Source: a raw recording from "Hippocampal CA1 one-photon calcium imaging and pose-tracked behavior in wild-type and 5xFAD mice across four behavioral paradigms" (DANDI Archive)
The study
The authors imaged dorsal CA1 in freely moving wild-type and 5xFAD (amyloid model of Alzheimer's disease) mice in three open-field paradigms and a contextual fear task. The collection is meant for asking how CA1 cells represent place, movement, objects and context across days, genotypes and treatments (saline or the NMDA-receptor blocker MK-801).

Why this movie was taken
It is one recording of many, the memory test of one 5xFAD male (F12, 11 months). He explored the chamber, got a footshock there a week later followed by MK-801 (0.3 mg/kg i.p.), and was returned 7 days after that; no shock or injection today. Left: GCaMP6s fluorescence (brighter when calcium rises) through a GRIN lens. Right: local dF/F above each pixel's 30th percentile, diffuse background removed, black 0 to white +23.6%. Pixels 2.5 µm. The 59.43 s excerpt starts 175 s into the session; each of 178 frames averages 10 raw frames (about 0.34 s), rigidly motion-corrected, so faster changes are blurred. Single cells may overlap with out-of-focus light. Scored freezing: 1.2-3.6, 19.8-21.6, 47.5-49.4, 50.7-51.9 s.

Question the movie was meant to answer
Which CA1 cells or regions change calcium during re-exposure, when, and does activity relate to moving or freezing?

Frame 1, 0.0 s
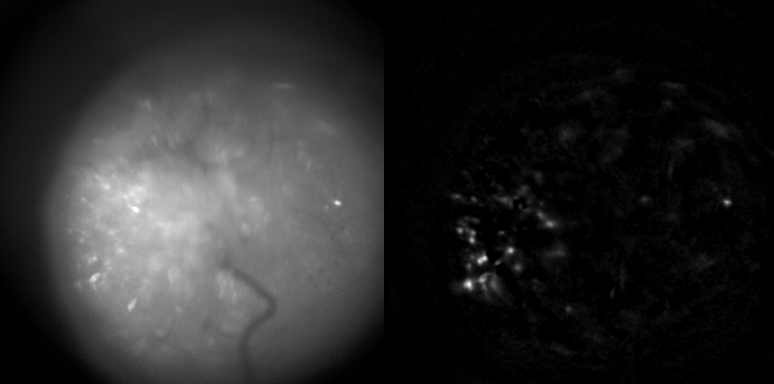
Dorsal CA1 cells are being viewed through the lens in a mouse re-exposed to the chamber where he was shocked a week earlier. Most are probably pyramidal cells, which combine inputs from CA3 and entorhinal cortex, but the CAG promoter driving GCaMP6s is not restricted to them, so interneurons may be labelled too. When a cell fires a burst, voltage-gated channels and NMDA receptors admit calcium, which GCaMP6s reports with a rise over a fraction of a second and a decay over a second or more, so one bright cell reflects recent spiking. In other work, sparse CA1 ensembles encode place and context, and some are reactivated during recall. Here amyloid pathology and the MK-801 given after the shock could both alter that code, but one animal cannot separate them.

At the start, before the first scored freezing bout, activity is sparse and regional. A dozen or more soma-sized spots are elevated in dF/F within the densely labelled cluster on one side of the field, and one isolated cell is active on the far side. A blood vessel absorbs light as a dark, bent line. Many cells that glow in the raw image are dark in dF/F, so their brightness is probably steady expression or resting calcium. The quiet remainder may be silent, poorly labelled or out of focus. Hazy patches probably mix neuropil and deeper cells.

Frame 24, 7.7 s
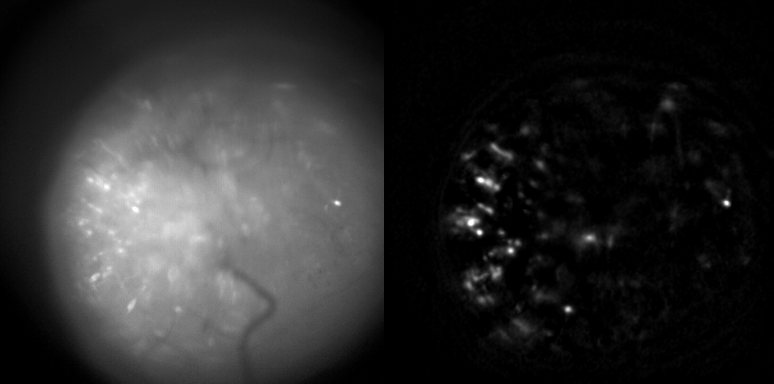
CA1 activity passes between cells while the mouse freezes and then resumes other behaviour. Freezing (1.2-3.6 s) does not silence the region: at 2.7 s a group at the cluster's outer edge and two neighbouring cells toward mid-field have elevated calcium, and both sets have dimmed by 5.0 s. Diffuse fluorescence in the raw image does dip by about 3% during the bout, when body motion is low, perhaps because neuropil input weakens.

The isolated far-side cell shows the opposite timing to the active cells. Its signal starts falling at about 1.3 s, is nearly lost by 2.7 s, recovers from 3.4-4.0 s as freezing ends, and peaks near 6.0 s. A cell below the main cluster switches on between 2.7 and 4.0 s and is still bright at 7.7 s; GCaMP6s decay alone would probably have dimmed it, so repeated bursts are likely. Within the cluster, one cell peaks near 5.0 s, dims and then brightens again twice by 7.4 s, as renewed bursts would do.

In other work, moving CA1 is theta-paced and place-tuned, while immobility favours sharp-wave ripples. Such a switch could redistribute firing here, but so could changes in position or attention, and one bout cannot establish freezing-tuned cells.

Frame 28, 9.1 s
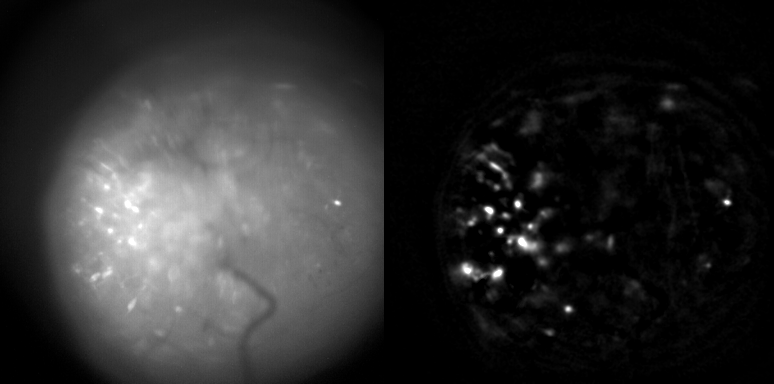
CA1 cells in the dense cluster are recruited one after another, outside any scored freezing bout, as the mouse starts to move more. Sources above about 9% dF/F rise from 7 at 7.1 s to 13-16 at 8.1-9.1 s. Cells at the outer edge that led at 7.7 s fade. Two deeper in the cluster then brighten by 8.1-8.4 s, followed by a pair on the lower side at 8.4-8.7 s, two more nearer mid-field by 8.7 s, and a compact group on the cluster's inner side at 9.1 s. Most rise within one or two frames, as GCaMP6s would after a burst. The whole field also brightens by about 6%, but the staggered onsets show that single cells are being recruited on top of that.

The body motion index climbs from 137 to 273 over these seconds, so movement is a plausible drive. In other work, place cells fire in turn as a mouse crosses their fields, which would fit if he is walking, although his position is not recorded here. The outer-to-inner order is probably incidental, since CA1 has little anatomical map of place.

The far-side cell and the one below the cluster stay bright, suggesting sustained firing. Thin lines on the far side at 8.4-8.7 s may be vessel edges shifting rather than calcium.

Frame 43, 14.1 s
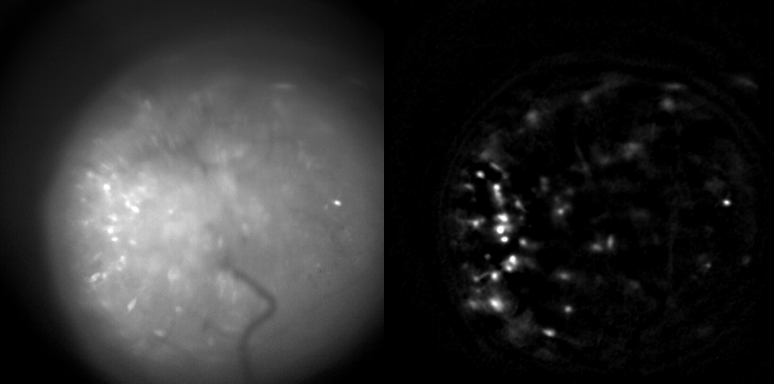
CA1 keeps replacing its active ensemble through the most vigorous movement of the minute: the body motion index averages 507 and then 688 from 10 to 14 s, and no freezing is scored, so this turnover does not need a switch between freezing and moving. Between 9 and 18 sources stay active at once, more than in quieter stretches, consistent with movement-related drive.

The lower-side pair that led at 9.1 s dims by 10.1 s, while the inner group lingers to 10.7 s. A cell in the upper cluster switches on by 10.7 s and stays strong to 13.4 s, longer than one burst's decay would readily explain, so it probably fired repeatedly. A mid-field neighbour is active at 11.4-12.4 s, then two others near it at 13.4 s, when a cell nearer the lower side also flares before dimming within a second. By 14.1 s several cells along the cluster's inner and lower sides are active together, probably sharing inputs or overlapping fields.

The far-side cell dips at 10.1-10.7 s and recovers by 12.4 s, so its firing was less steady than I suggested, though tissue movement may contribute: vessel-like lines appear then. The cell below the cluster weakens slowly.

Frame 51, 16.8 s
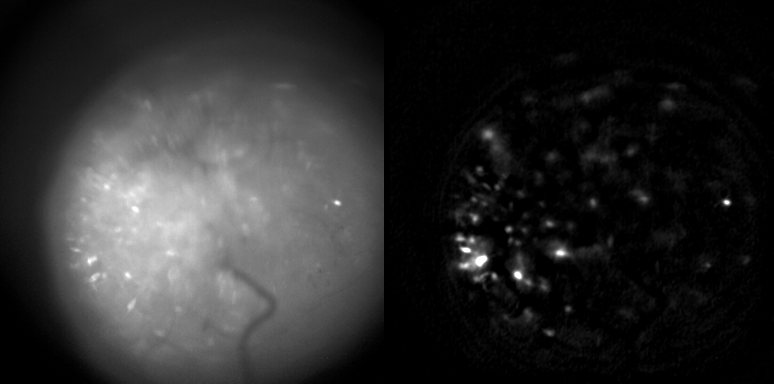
CA1 hands activity to a new ensemble again, with no freezing scored, and this time the order runs roughly from the cluster's inner side to its outer edge. That reverses the earlier sequence and supports the view that such order is not a fixed wave through the tissue. The row of inner and lower-side cells active at 14.1-14.4 s mostly fades by 15.8 s, about as fast as GCaMP6s would decay once firing stops. A tight inner group takes over at 15.1-15.8 s.

By 16.5 s several outer-edge neighbours and one lower inner cell have switched on. At 16.8 s another outer cell is much brighter and a mid-field cell flares within one frame, probably after a burst. The outer neighbours may share inputs or place fields, though scattered light, or a small focus shift revealing several fine spots there, could exaggerate their synchrony.

The far-side cell stays bright throughout, so its activity is not tied to either ensemble.

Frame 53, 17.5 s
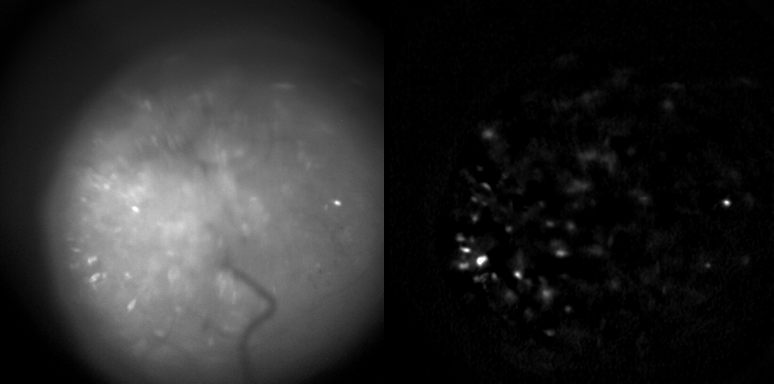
CA1 falls into a brief lull as the mouse goes quieter, still more than two seconds before the next scored freezing bout. The body motion index averages 96 from 16 to 18 s, after 406 in the two seconds before, and sources above about 9% dF/F halve from 10 at 16.8 s to 5 at 17.5 s. The mid-field cell that flared at 16.8 s loses much of its signal by 17.5 s and the lower inner cell also weakens, as expected when a burst ends and calcium is pumped out and buffered while GCaMP6s slowly releases what it bound. The brightest outer-edge cell falls much less, so it probably kept firing or started from a higher calcium load, and its immediate neighbours dim only partly.

Recruitment has not stopped: a soft-edged source below the lower inner cell brightens by 17.5 s, probably a deeper cell or neuropil, and a diffuse mid-field patch peaks at 17.1 s.

The raw image also dims by about 6% across the field in this time without measurable sideways movement. This could be weaker input to the whole neuropil as movement slows, although a change in focus or blood volume could look similar. The far-side cell remains active.

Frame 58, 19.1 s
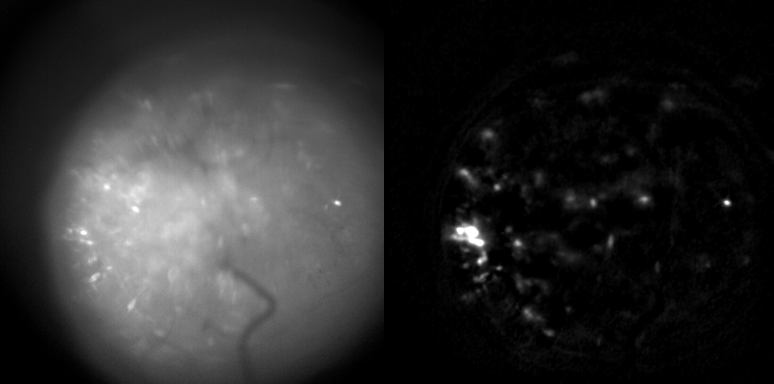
CA1 builds a compact, strongly active group at the cluster's outer edge in the last second before the next scored freezing bout (19.8 s), so the lull at 17.5 s was brief. One cell there brightens at 17.8 s and its neighbour flares by 18.1 s. The first fades by 18.5 s while the second stays bright, and adjoining cells join at 18.8-19.1 s until they merge at the display's ceiling, hiding their true peaks. The raw image brightens at the same spots. Stepwise recruitment suggests several neurons bursting on shared or successive inputs, though scattered light probably inflates the apparent group. The outer cell that led at 17.5 s keeps declining.

Away from the cluster, a mid-field cell switches on at 18.1 s, peaks about 18.5 s and decays by 19.1 s, like a single burst; its neighbour toward the far side rises more slowly and persists.

The mouse does not look progressively slower on average: the body motion index is 221 for 18-20 s, up from 96 in the two seconds before. A renewed bout of movement or his position could therefore drive this group as well as anything linked to the coming freeze.

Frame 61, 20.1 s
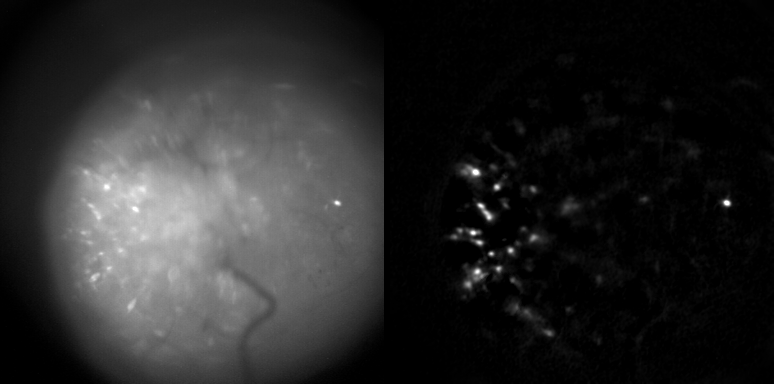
CA1 moves from one compact active group to an ensemble spread across the dense cluster as scored freezing begins (19.8 s). The outer-edge group breaks up into separate spots: one of its cells still holds about four fifths of its displayed signal at 20.1 s, while an adjoining cell falls to about two fifths over a second. That difference fits separate neurons whose bursts ended at different times, with GCaMP6s decaying normally.

Upper-outer cells and several inner and lower cells brighten by 19.5 s, before the scored onset, so freezing as scored cannot have triggered them. By 19.8 s an elongated source, two neighbours or a soma with its proximal dendrite, has joined and many cells are active together. Most keep the same pattern but weaken by 20.1 s. The whole raw image dims with them, by about 6% between 19.5 and 20.1 s, much as in the lull at 17.5 s, so the drop is not unique to freezing.

In other work, slowing mice show sharp-wave ripples that co-activate CA1 cells, a possible cause these averaged frames cannot test; head movement while stopping could also sharpen many spots together. Mid-field cells fade, while the far-side cell stays active into freezing, unlike in the first bout.

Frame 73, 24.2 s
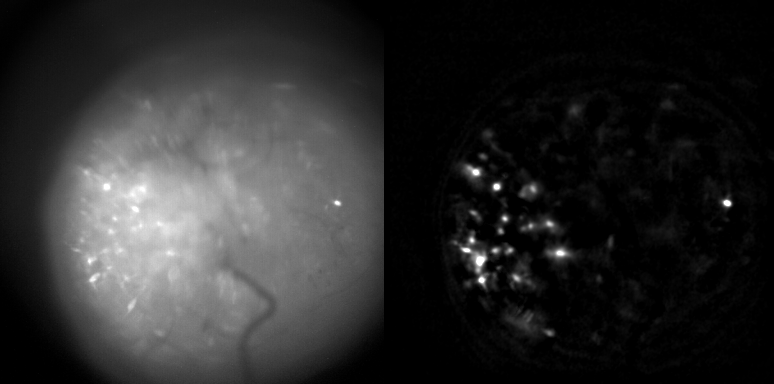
CA1 keeps firing through the second freezing bout but concentrates it in fewer cells, then recruits a broader ensemble after freezing ends at 21.6 s. During immobility, the elongated source in the dense cluster fades while the same outer-edge cells that led just before freezing flare back to the display ceiling at 20.8 s and stay active at 21.5 s, probably from renewed strong bursts. Their activity therefore spans the freezing onset and does not belong to freezing alone. A soft-edged cell above the cluster flares only at 21.5 s. The raw image stays dim throughout the bout.

After freezing, a lower outer cell leads at 22.2-22.8 s as that edge group declines, and it dims at 23.5 s while a neighbour brightens. By 24.2 s it is bright again, suggesting renewed bursting, alongside upper-outer cells, inner cells and a newly active mid-field cell. Movement has resumed by then (the motion index rises from 53 to over 160), which could drive this, but the delay of over two seconds argues against a simple freezing-offset response. Many spots also sharpen in the raw image, so a focus shift may exaggerate the breadth.

The far-side cell stays active throughout, so its near-silence in the first bout was not a consistent freezing response.

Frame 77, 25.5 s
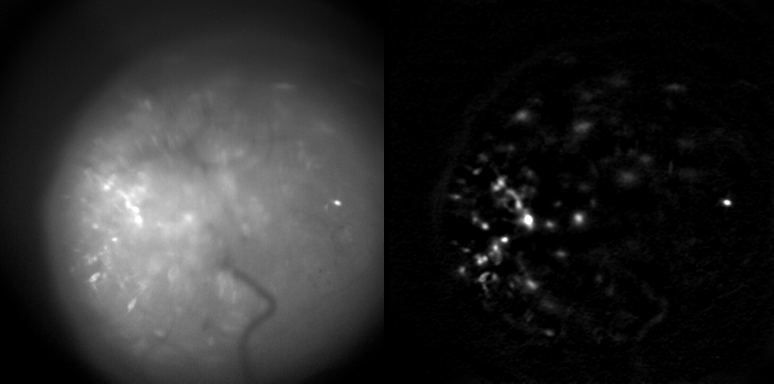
CA1 lets the broad post-freezing ensemble decay and recruits new cells, still with no freezing scored. The elongated mid-field source fades steadily over about a second, and several upper- and lower-outer cells also weaken, consistent with bursts ending and GCaMP6s releasing calcium. Two mid-field neighbours switch on by 24.5 s. One brightens to 24.8-25.2 s and stays active, while the other is nearly gone by 25.5 s, so nearby cells did not share one time course.

On the cluster's inner upper side, a chain of sources brightens at 25.2 s and becomes a branched band ending in a very bright, soma-sized spot at 25.5 s, matched in the raw image. It could be one neuron with processes, but CA1 apical dendrites usually run along the viewing axis, so several adjoining cells bursting together is at least as likely.

The vessel outline appears in dF/F at 25.5 s, so a small tissue or focus shift may exaggerate this pattern. The far-side cell stays active.

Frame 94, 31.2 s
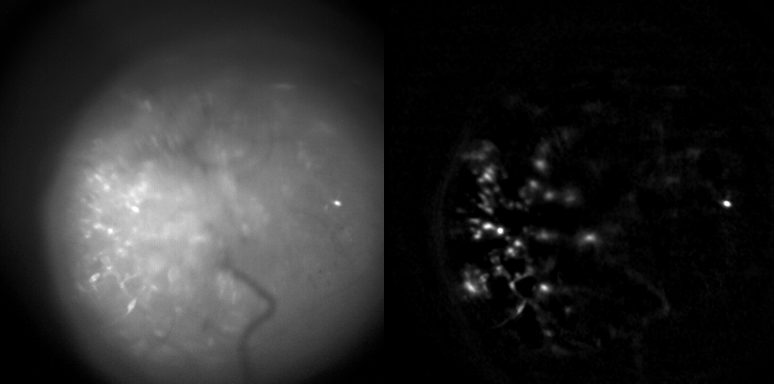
CA1 narrows to a few strongly active cells, its quietest stretch so far, and then broadens over about a second, all without scored freezing. The branched band fades by 26.5 s while its bright soma-sized end dims more slowly, so the band and the spot did not share one time course; this leans toward several cells, although thin processes can also clear calcium faster than a soma. A mid-field cell and a lower outer cell flare at 26.5 s, and the mid-field one is nearly gone by 27.5 s.

A tight lower group leads at 28.2 s, then one lower cell reaches the display ceiling at 29.2 s and partly decays by 30.2 s, as after a strong burst. Only two to four sources exceed about 9% dF/F from 28.9 to 30.2 s, as body motion falls to one of its lower values. An upper-outer cell with a short tail, probably a proximal dendrite, flares at 30.2 s as its neighbours stay quiet, suggesting cell-specific input.

From 30.6 to 31.2 s many cells brighten, and a spindle-shaped soma at the cluster's lower edge comes up gradually with a branching network beside it. Shared drive is possible, but soma, tail and branches also sharpen together in the raw image, so a local focus change probably contributes. The far-side cell stays active.

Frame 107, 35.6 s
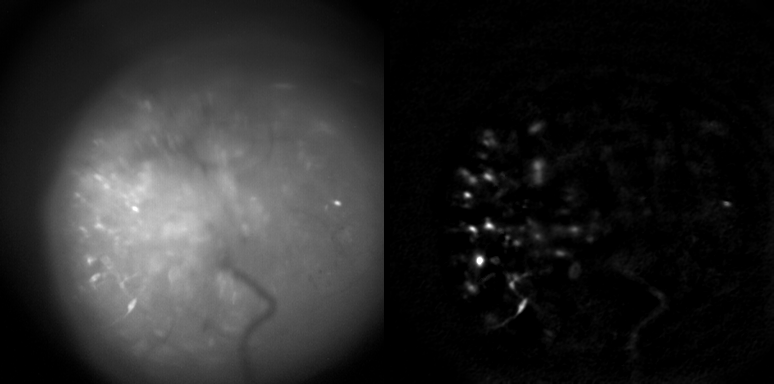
CA1 keeps rotating its active cells without scored freezing, while the spindle-shaped soma climbs to a plateau by about 33 s and then barely fluctuates. That persistence argues against a momentary jolt at 31.2 s. A smooth, flat signal from a soma that was already visible before, with its tail and the neighbouring branches sharpening alongside, fits a lasting local focus change at least as well as sustained calcium. Its shape could fit an interneuron or a tilted pyramidal cell, a guess without a cell-type label.

The broad ensemble lasts to 32.6 s, then thins. At 33.2-33.6 s an upper inner cell flares to the display ceiling, matched in the raw image, and fades over about a second, like a strong burst ending. A row across mid-cluster peaks alongside it, upper-outer neighbours follow by 34.2 s, and a lower outer cell flares at 35.6 s. One small outer cell is active at 32.6 s, silent at 34.2 s and active again by 34.9 s, so it probably burst twice.

The far-side cell declines from 33.2 s to about a third of its signal by 35.6 s while the mouse is not scored freezing, further weakening any link between its dips and freezing. The fine structure of the whole field starts to shift as it fades, so a focus change may contribute.

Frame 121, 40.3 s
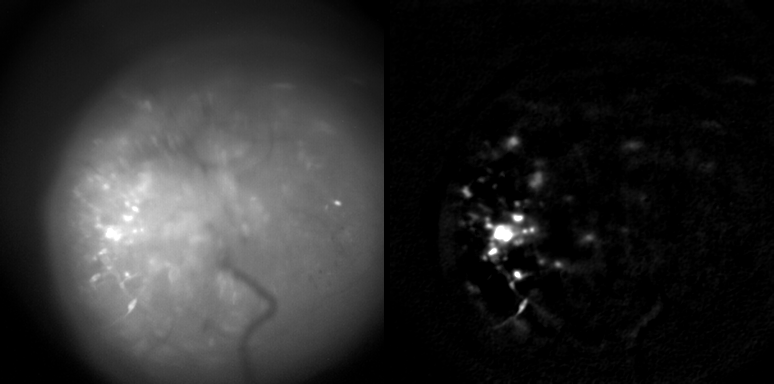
CA1 passes activity through individually bursting cells and then builds another compact group, with no freezing scored. Two upper inner cells flare at 36.3 s and dim by 37.3 s, when a cell on the cluster's inner side reaches the display ceiling. It stays there to about 38.6 s and fades over about two seconds, as expected when GCaMP6s releases calcium after strong bursts. A lower cell switches on at 37.9 s and stays bright, probably by firing repeatedly, while a soft upper mid-field source, perhaps a deeper cell, peaks near 38.6 s.

By 39.6 s a row of neighbours lights up mid-cluster, and by 40.3 s it grows into a saturated group that also brightens the raw image. Shared input is likely, though scattered light inflates its size.

The spindle-shaped soma stays elevated as its upper branches fade and return, so those branches may belong to other cells or shift in focus. The far-side cell reaches the floor of its dF/F scale by 36.6 s and stays there. Fine structure across the field, vessel edges included, shifts over the same seconds, so optics and firing are hard to separate. Its raw contrast falls by well over a third while static structure around it loses only about 6%, which leaves a real drop in calcium likely as well.

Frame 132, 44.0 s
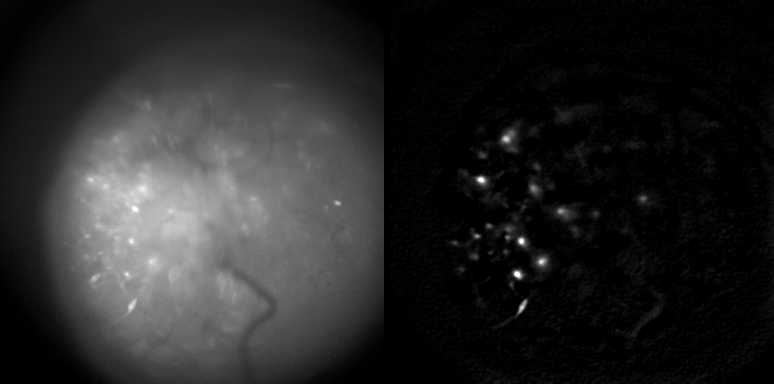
CA1 lets its compact mid-cluster group decay and shifts activity toward mid-field, with no freezing scored. The saturated group resolves into adjoining cells by 41.0 s, and its two brightest have lost about 40% of their displayed signal by 41.6 s, supporting several neurons whose bursts ended together. An outer-edge cell then flares at 41.6 s and fades as many small neighbours show modest signals at 42.3-42.6 s.

A mid-field cell flares at 42.6 s and has mostly decayed by 43.3 s. A broad source nearer the cluster then peaks, also brightening the raw image; its soft halo suggests deeper cells or neuropil. An inner cell peaks alongside it and stays active.

A lower cell dims from 42.3 s but is bright again at 44.0 s, probably after renewed bursting. A more distant mid-field cell, active from 41.0 s, declines slowly, probably with repeated firing.

The spindle-shaped soma stays elevated as its upper branches fade again, weakening the single-cell reading. The far-side cell remains silent in dF/F yet visible in the raw image with an unchanged outline. Simple defocus would broaden it, so this favours lower calcium, although the field-wide shift persists.

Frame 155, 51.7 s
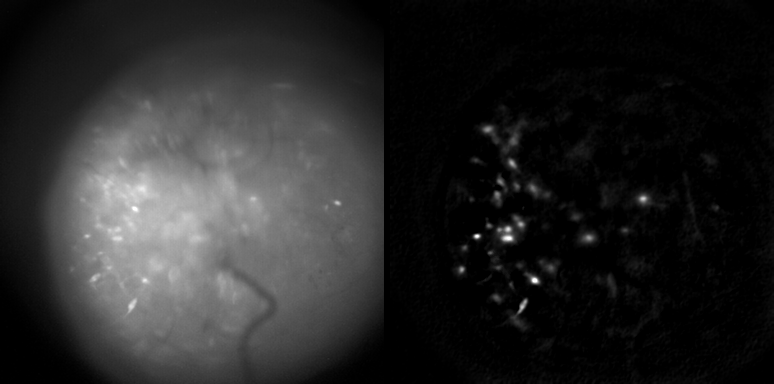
CA1 activity changes strongly around and within freezing bouts, with no single freezing state. Before the third bout, an inner mid-field group is strongly active at 45.3 s but has faded by 46.7 s. A lower row leads at 46.0 s, and then a tight mid-cluster group reaches the display ceiling at 47.0-47.3 s, just before scored onset, so freezing as scored cannot have triggered it. Other mid-cluster and outer cells are active at 47.7 s; nearly all are weak by 49.0-49.7 s, when only one to three sources exceed about 9% dF/F and body motion is at its lowest. Nearly as few were active around 29 s without freezing, so quiet does not require it.

Between bouts, the mid-cluster cells light up again at 50.4-50.7 s, at the fourth onset, and two of them are still bright at 51.7 s. By then upper cells, a lower cell and mid-field sources have joined, without a larger total. The mid-cluster cells also fired at 40.3 s, so they are not freezing-specific. The distant mid-field cell is bright in both bouts and weak between them, but it was also active before freezing, so position or ongoing input could explain it.

The spindle-shaped soma stays elevated. The far-side cell remains essentially silent through a full bout, unlike the second, further evidence against a fixed freezing response.

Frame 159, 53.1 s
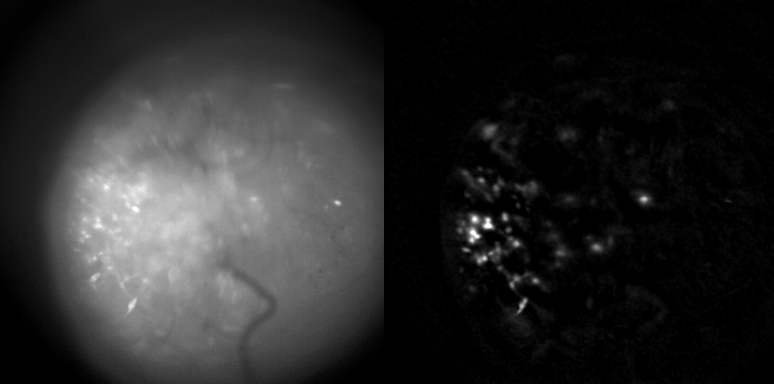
CA1 shifts activity from mid-cluster cells to the outer edge as the fourth freezing bout ends (51.9 s). The bright mid-cluster pair dims by 52.0 s and is weak by 52.4 s, while two adjoining outer cells switch on at 52.0 s, reach the display ceiling by 52.4 s and stay bright, suggesting repeated or strong bursts. Their neighbours join at 52.7-53.1 s, so recruitment is stepwise.

The onset coincides with freezing offset, whereas broad recruitment lagged the second bout by over two seconds, so a consistent offset response is unsupported. Vigorous movement is not the drive either: the body motion index averages only 60 from 52 to 54 s, among the lowest of the minute, although no freezing is scored. Position, attention or small movements remain possible.

Mid-field, a soft source peaks at 52.4 s and fades, then another flares at 52.7 s close to, but slightly displaced from, the one active during freezing, so it is probably a neighbour. The distant mid-field cell stays bright after freezing, further weakening any freezing link. The far-side cell remains silent.

Fine branches near the persistently elevated spindle-shaped soma return as smeared bands appear at the upper outer edge, so tissue or focus movement may contribute by 53.1 s.

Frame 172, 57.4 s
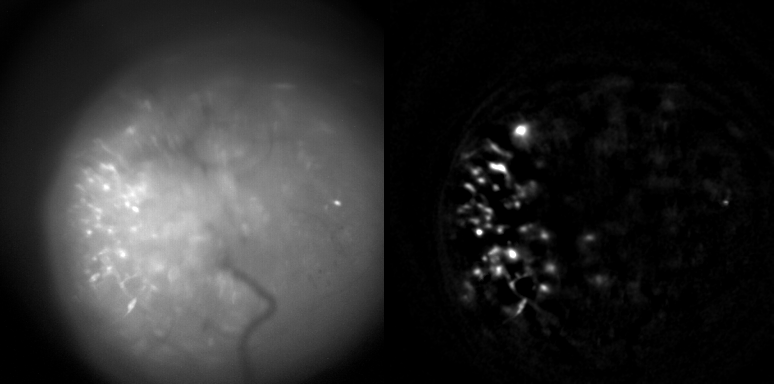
CA1 briefly widens its post-freezing ensemble, lets it fade, then recruits the broadest one of the minute, with no freezing scored. At 53.4 s about 16 sources exceed 9% dF/F, including a mid-field cell and a lower cell near the spindle-shaped soma. The mid-field cell is nearly gone by 54.4 s, as after one burst, and the brightest outer-edge cell loses half its signal within 0.7 s. The distant mid-field cell outlasts freezing by over two seconds before fading, so it probably follows position or ongoing input rather than immobility.

After weak activity at 55.1 s, an upper-outer cell and a mid-cluster row lead, and about 20 sources are active at 56.4-57.4 s, as body motion rises from 124 to 192. Elongated upper bands and branches near the spindle-shaped soma sharpen too, so focus movement may exaggerate this breadth. By 57.4 s a cell above the cluster flares to the display ceiling while several others dim, favouring its own burst. The far-side cell returns weakly from 54.4 s and peaks near 56.7 s at about half its earlier signal, perhaps resuming firing; field-wide fine structure had returned toward its early state shortly before, so the optics could contribute.

